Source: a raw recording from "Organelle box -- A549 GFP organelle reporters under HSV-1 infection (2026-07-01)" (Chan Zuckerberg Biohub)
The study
Live A549 human lung adenocarcinoma cells, each well carrying one GFP-tagged organelle marker, are filmed uninfected or with mCherry-tagged herpes simplex virus 1 (HSV-1) at MOI 3.

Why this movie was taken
It is one uninfected control field (well A2) of the H2BC21 chromatin-marker set, which has 9 control fields and 16 infected fields (well B2). The collection allows organelles to be compared with and without infection. Top left: GFP-H2BC21, a maximum projection that may not span the cells' whole depth. Top right: label-free phase, one plane, reconstructed from brightfield. Bottom left: the virus's mCherry channel, one plane, which reports infected cells; no virus was added to this well. Bottom right: Hoechst (DNA), one plane. Spinning-disk confocal, 0.351 µm per pixel. Seven frames, at 0, 3, 6, 9, 12, 15 and 18 h after virus was added to the infected wells. Cells can move, divide or detach unseen between frames. Contrast is fixed; fluorescence is reduced in size and shown with gamma 0.7, and the brightest parts can saturate. Bleaching, drift and focus are not corrected. Fields of one well may overlap and are not independent replicates. The field was not chosen for what it shows.

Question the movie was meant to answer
What do chromatin, nuclei and cell appearance do over 18 h without virus, as a baseline for the infected wells?

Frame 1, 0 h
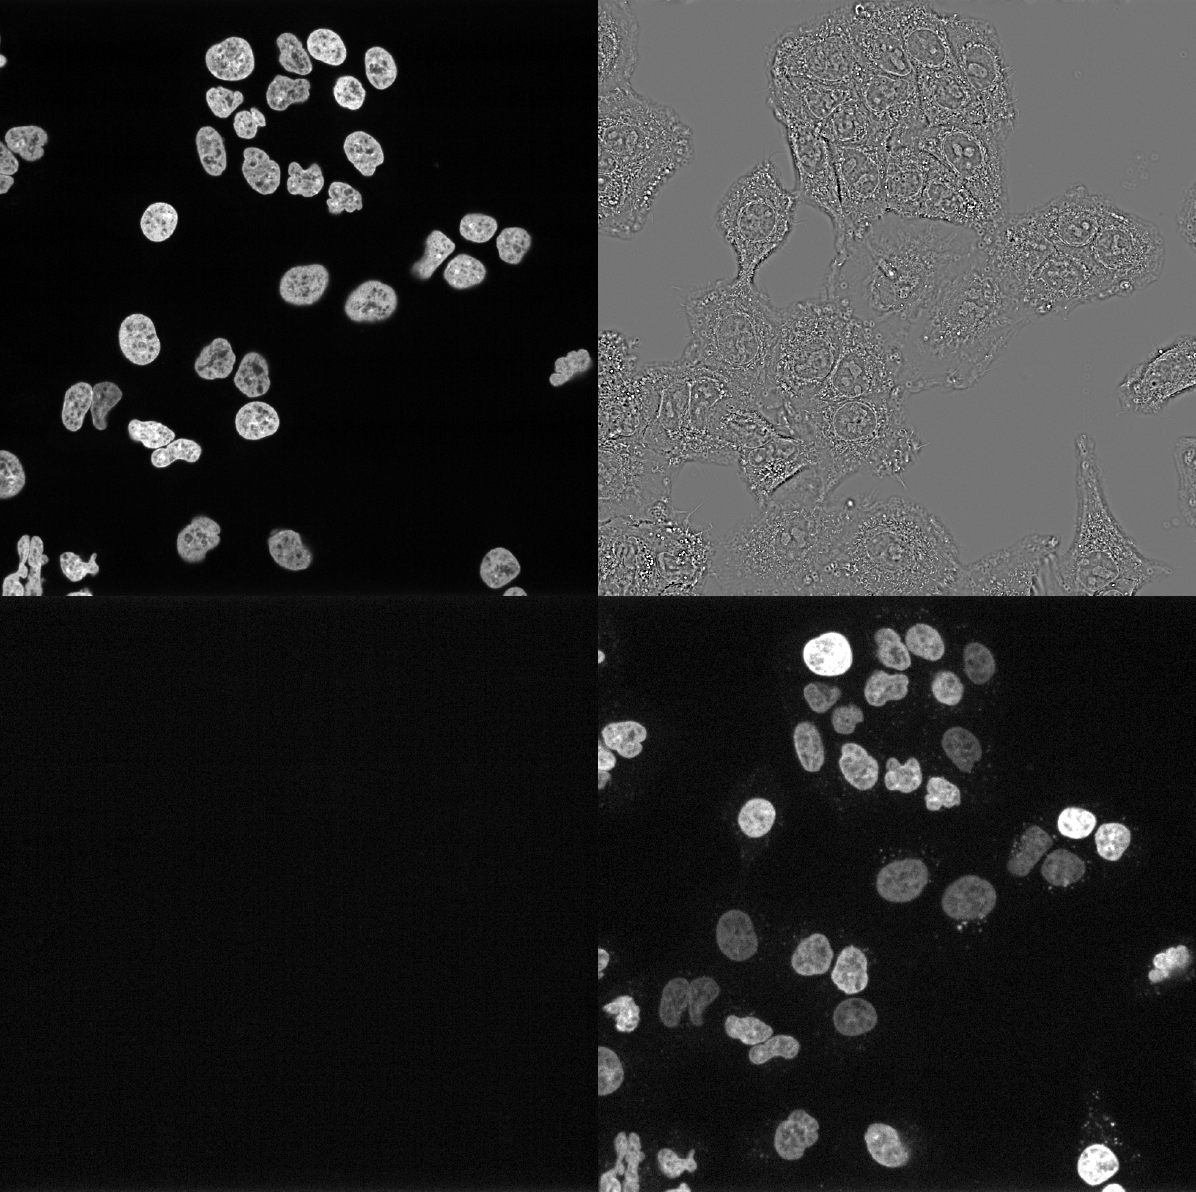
These A549 lung carcinoma cells package their DNA into nucleosomes, and GFP-H2BC21, a tagged core histone H2B, incorporates into them, so its signal maps chromatin. Hoechst binds the DNA itself. In infected wells, HSV-1 would build replication compartments in the nucleus and push host chromatin aside; this well asks what nuclei do over 18 h without that pressure.

At 0 h the visible nuclei all look to be in interphase: chromatin fills each one in a fine mesh, with no condensed mitotic plates or separating chromatids. The dark holes in the H2B signal are chromatin-poor regions, the larger ones probably nucleoli, which phase also shows as dense bodies. Holes alone are therefore not a sign of infection. Many nuclei are lobed or indented, some deeply, at the lower left, fitting the irregular nuclei of an aneuploid cancer line.

The cells form cohesive epithelial islands with open substrate between them, so there is room to spread and divide. Hoechst varies far more between neighbours than H2B does, probably reflecting dye uptake or efflux as well as DNA content. A few Hoechst-stained nuclei at the left edge lack GFP, so not every cell expresses the reporter. The mCherry channel shows no signal, as expected without virus.

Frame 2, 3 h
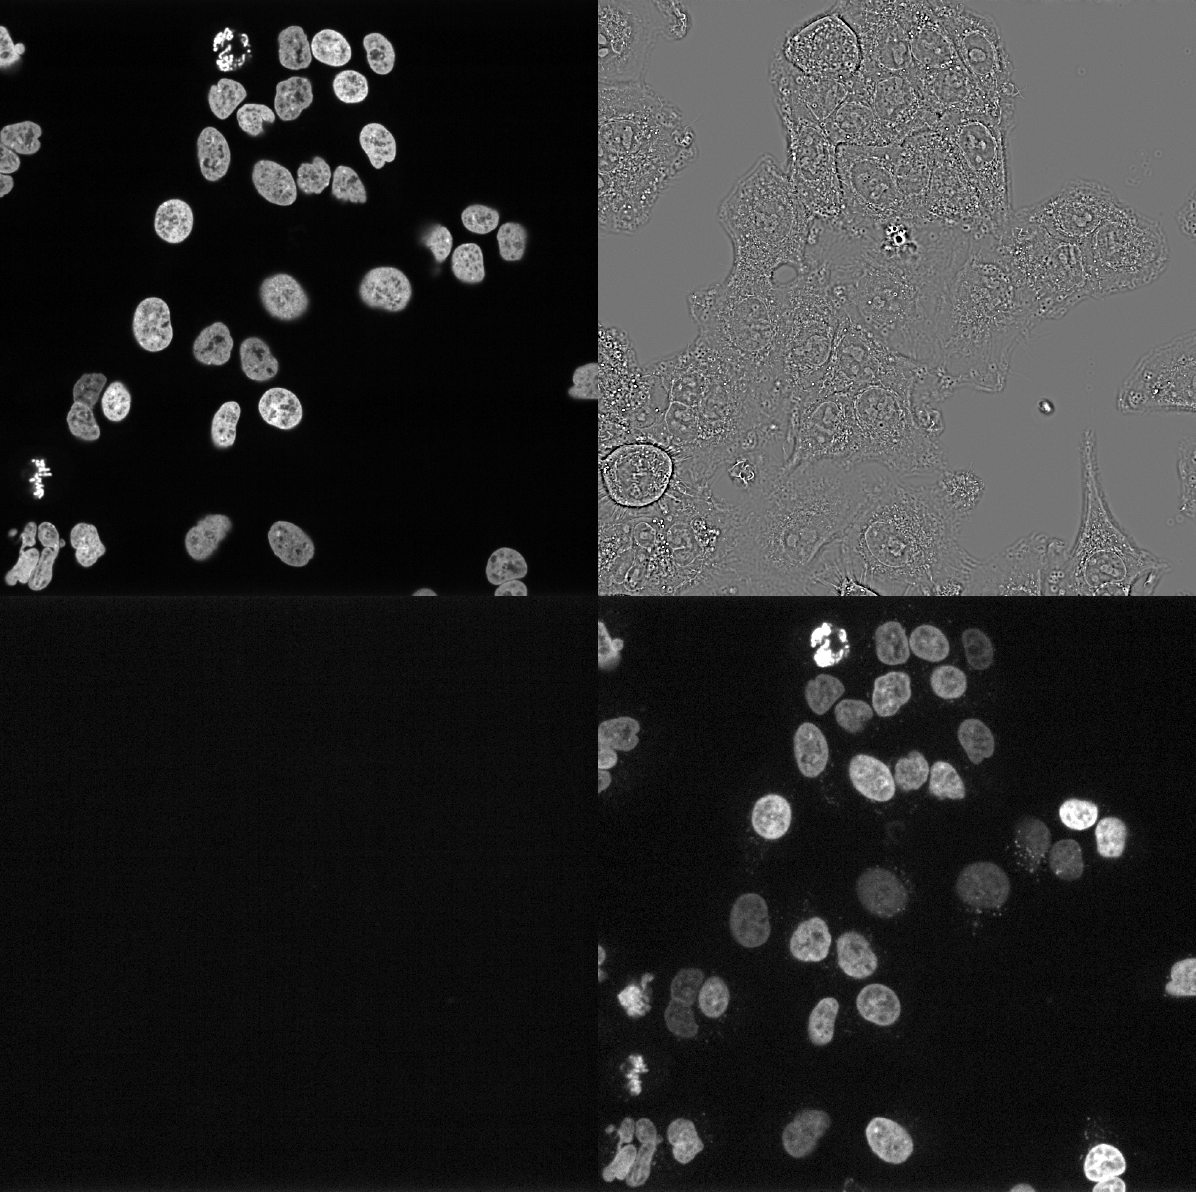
Two cells have entered mitosis, so this uninfected population is cycling. The cell at the top of the upper island, whose nucleus at 0 h was among the largest and carried about twice the median H2B signal (consistent with replicated chromatin in G2) as well as very strong Hoechst, now has clumped chromosomes around a clear centre, a prometaphase-like ring. A second, near the left edge, has gathered its chromosomes into an uneven plate with protruding arms, probably late prometaphase or metaphase seen side-on. H2B and Hoechst match in both. In phase the left-edge cell is round, while the island cell is sharply bordered but still angular between its neighbours, as expected when mitotic cells loosen adhesion and raise cortical tension.

Interphase nuclei have also changed shape: several lobed ones, notably along the upper island's lower border, are now smoother, so their lobes were not all fixed. Cells spreading or shifting mechanical load is a possible cause. The lower-left cluster remains deeply lobed, with small chromatin bodies alongside, possibly micronuclei. With no mCherry signal, condensation and reshaping here are baseline behaviour.

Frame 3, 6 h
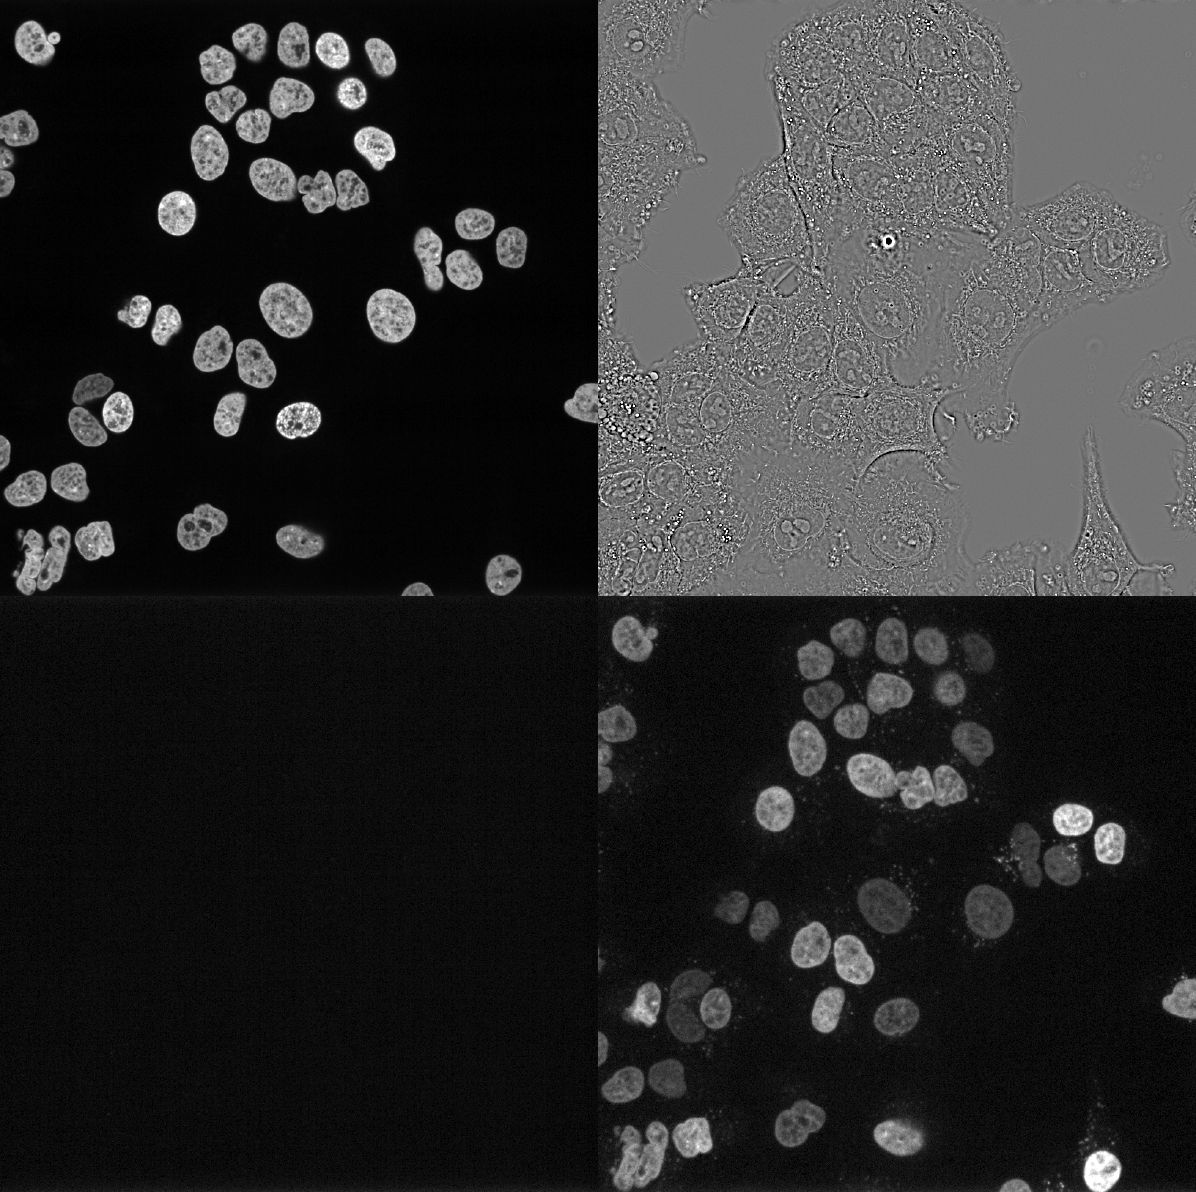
Both mitotic cells have apparently finished dividing: each set of condensed chromosomes has been replaced by two nuclei with interphase-like meshwork, and in phase the rounded cell near the left edge has given way to two flat, adherent cells. The daughters have therefore decondensed their chromatin, rebuilt nuclei and re-spread within 3 h. A third cell, left of centre, probably divided entirely between frames: its single large nucleus is now two small ones whose H2B adds up to the parent's, both still weak in Hoechst. One carries a chromatin bud, possibly from a lagging chromosome or a nuclear bleb.

Another cell, below centre, may be next. Its H2B has become coarsely granular, the most uneven texture in the field, inside a still-intact nuclear outline, suggesting prophase. Its mean H2B has not risen, and its Hoechst has fallen by half, so the texture is the evidence. A small round nucleus in the upper island is almost as coarse. Two large central nuclei now hold about twice the typical H2B, consistent with late S or G2.

Interphase nuclei keep reshaping: one near the lower border is now clearly bilobed and another, to the right, dumbbell-like, though both were less sharply focused at 3 h. mCherry remains absent.

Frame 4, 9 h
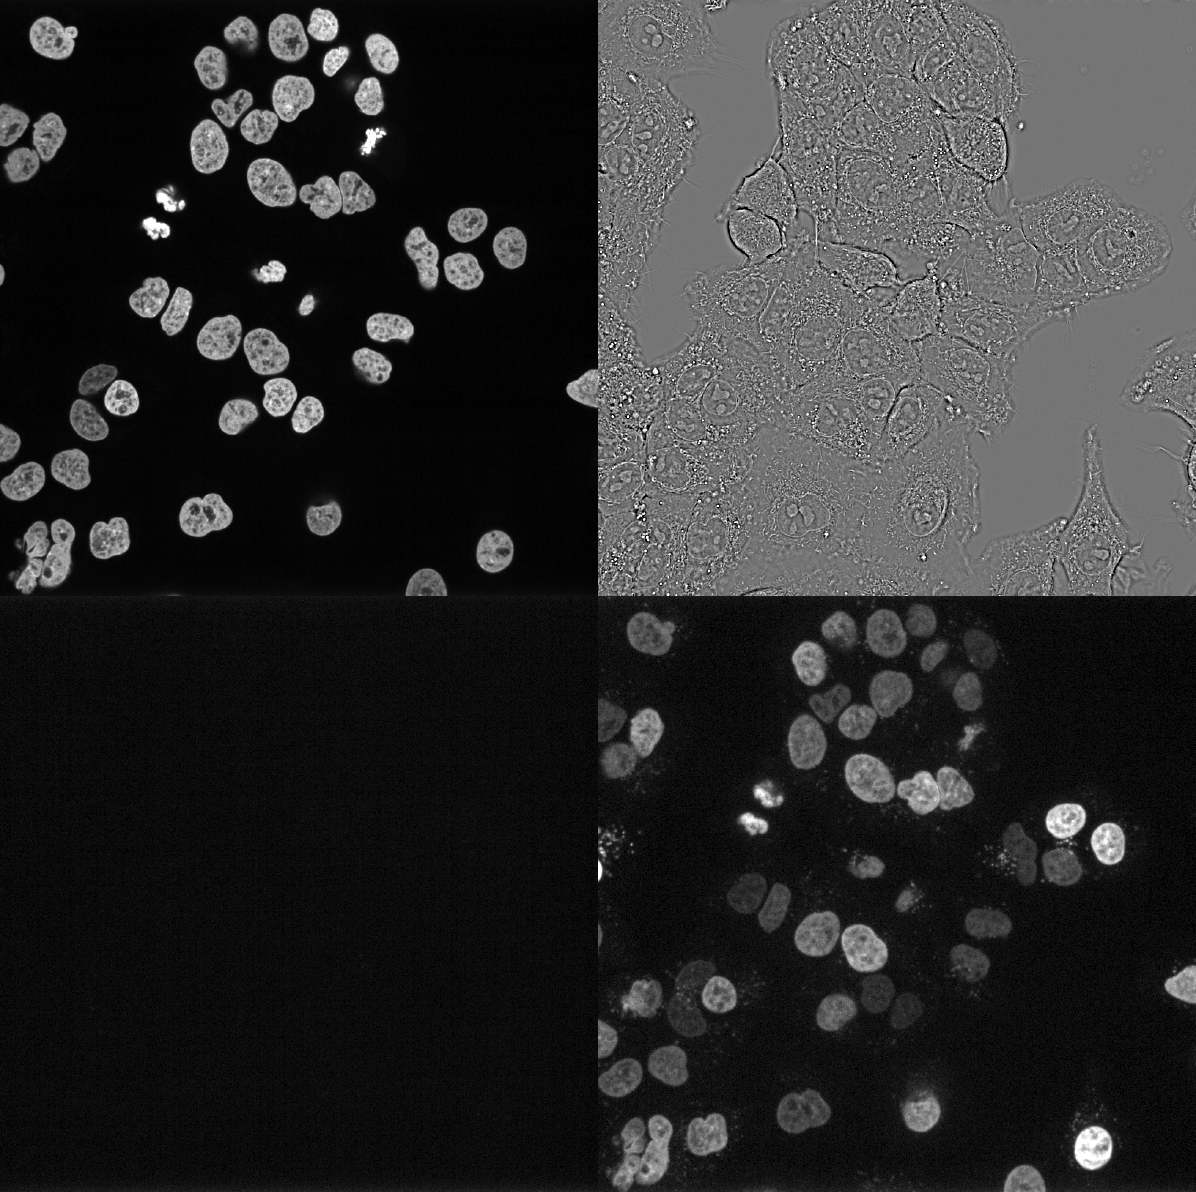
Division has become the dominant activity: at least six cells have divided or are dividing, caught at different stages, so the cells are cycling asynchronously. The suspected prophase cell below centre has been replaced by two interphase-like nuclei, supporting that call. The large nucleus to its upper right has also given way to a pair, whose H2B adds up to about that of the large nucleus, fitting a G2 cell sharing out its chromatin. In the upper island's right half, two nuclei, one of them coarsely granular at 6 h, have become three plus a faint fourth out of focus, so at least one more division was missed there. The big central nucleus has become two compact, bright chromatin masses, probably late telophase; their unequal size may reflect tilt or focus. At the upper island's left edge, two condensed sets sit in adjoining rounded cells, so cytokinesis is under way or just finished. On its right side, another cell has rounded around an irregular plate, probably prometaphase or metaphase.

The small daughters seen left of centre at 6 h have enlarged by about a quarter, and their H2B has dimmed as chromatin spread out; the bud is no longer distinct. The bilobed, dumbbell-shaped and lower-left lobed nuclei persist. mCherry remains absent.

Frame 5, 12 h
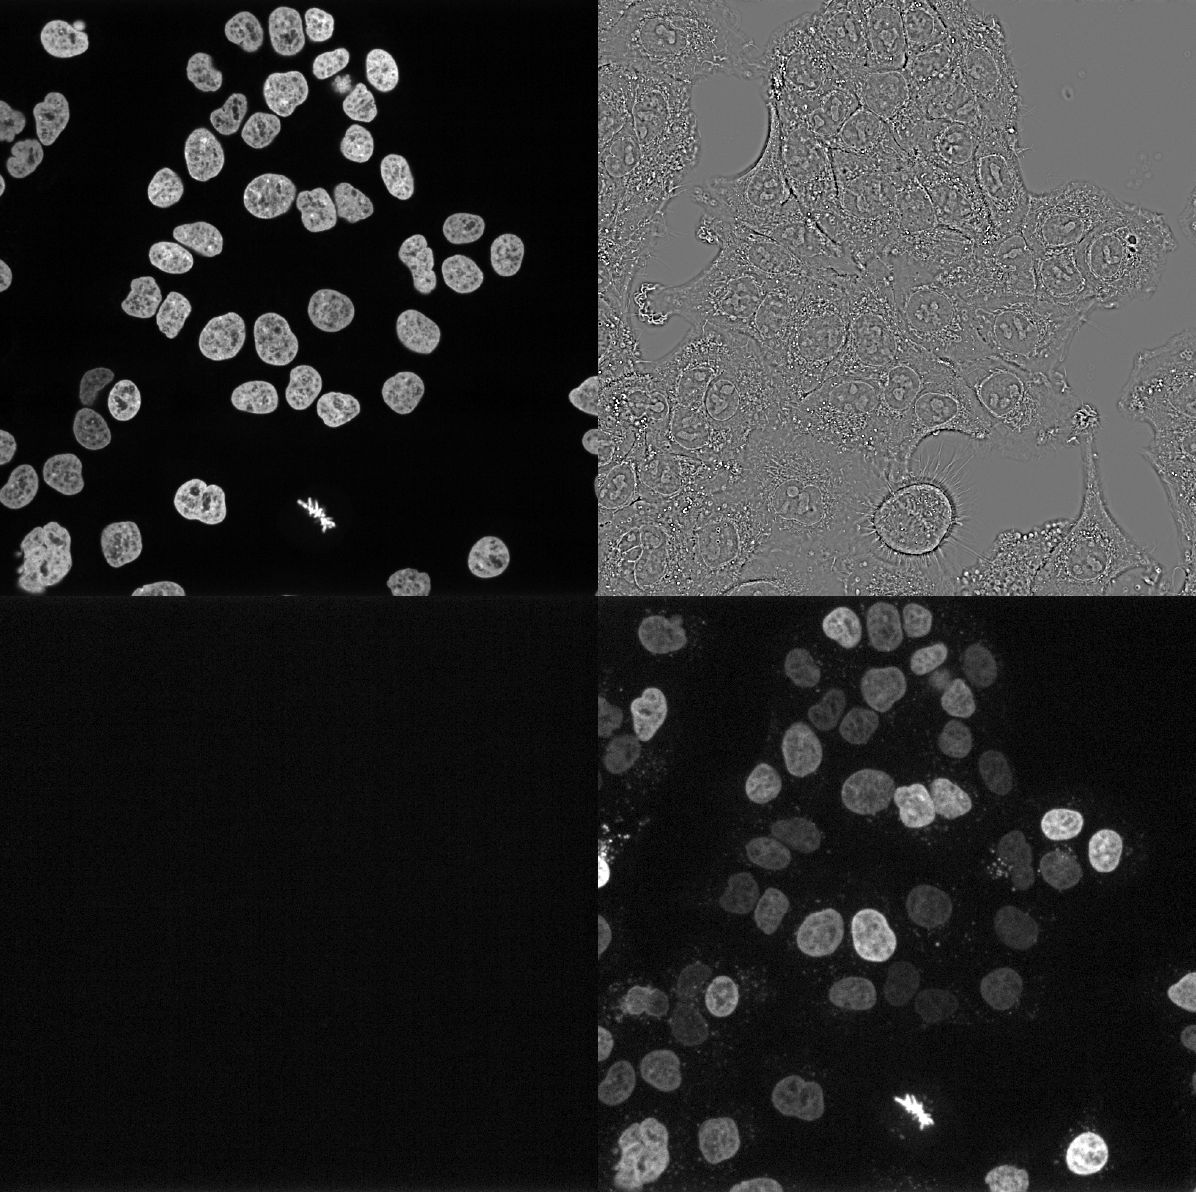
All three divisions caught in progress at 9 h appear to have finished, and their daughters have rebuilt interphase nuclei. The upper-right plate has been replaced by two meshwork nuclei. Three new nuclei lie at the island's left edge and one near the centre, enough to account for the left-edge and central pairs. Two of the left-edge three are probably the local daughters; the third probably came from the central telophase, in which case the central daughters now lie about 50 µm apart. Which one is which stays open: a weak Hoechst match points to the nucleus nearest the centre, but Hoechst changes within single nuclei, one in the upper centre having lost half its level since 9 h.

Meanwhile the large, flat cell below centre has entered mitosis. Its chromosomes form a metaphase-like plate seen side-on, with projecting arms, and its rounded body remains tethered by radiating retraction fibres, along which daughters re-spread in other cells (PMC7614879).

Younger daughters on the right have enlarged and smoothed their nuclei. The bilobed and dumbbell nuclei persist; the bilobed one now holds almost twice its 6 h H2B, consistent with S phase or rising reporter. The lower-left cluster looks like one broad, lobed mass, though phase shows boundaries inside it. mCherry remains absent.

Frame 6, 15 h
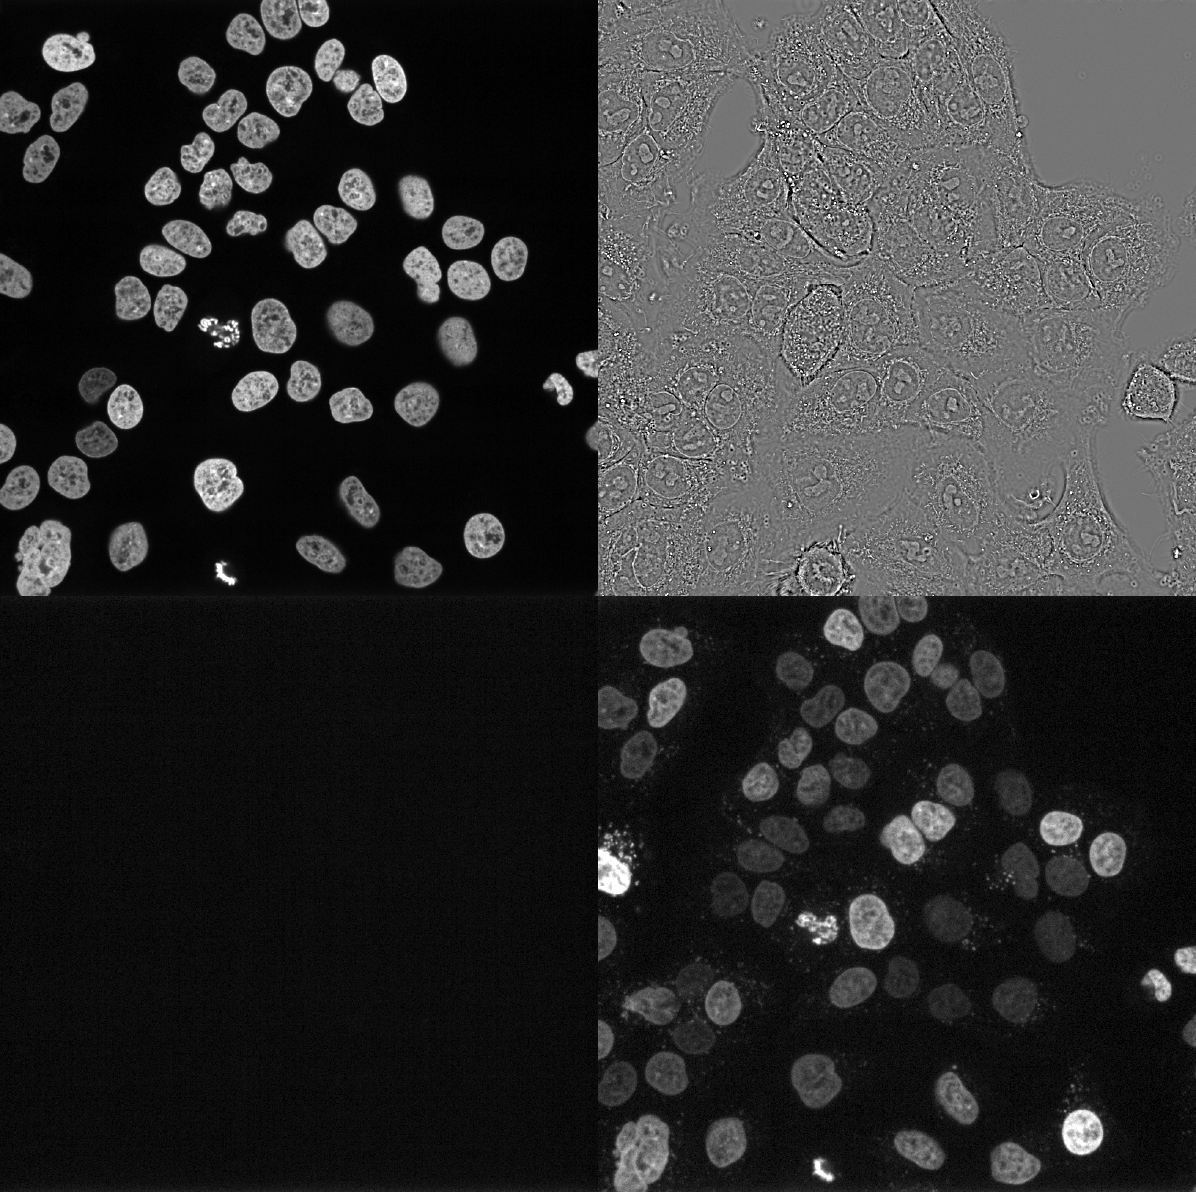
Division continues across the island, with more cells entering and leaving mitosis. The metaphase cell below centre has split its chromosomes into two elongated interphase nuclei, in flat, spread cells. Two large nuclei in the upper centre have apparently each given way to a smaller pair. Position, supported by similar Hoechst within each pair, suggests which daughters belong together, and their knobbly outlines suggest envelopes still reshaping after mitosis. At the right edge, two adjoining rounded cells hold compact, Hoechst-bright chromatin, probably sisters just out of mitosis.

Sisters need not keep matching Hoechst, however. The two apparent daughters of the first mitosis, at the top of the island, now differ about fourfold, although both still have a similar H2B level.

A large nucleus left of centre has become clumped chromosomes around a clearer middle, probably prometaphase; its body has a sharp border but is not fully round. At the bottom edge, a rounded cell carries a curved, compact chromosome set, probably a metaphase plate, though a second set could lie outside the field.

The bilobed nucleus has become rounder with one notch and now holds more than twice its 6 h H2B, so a persistent lobe can remodel without division, perhaps as the cell prepares to divide. The dumbbell and lower-left lobed nuclei persist. mCherry remains absent.

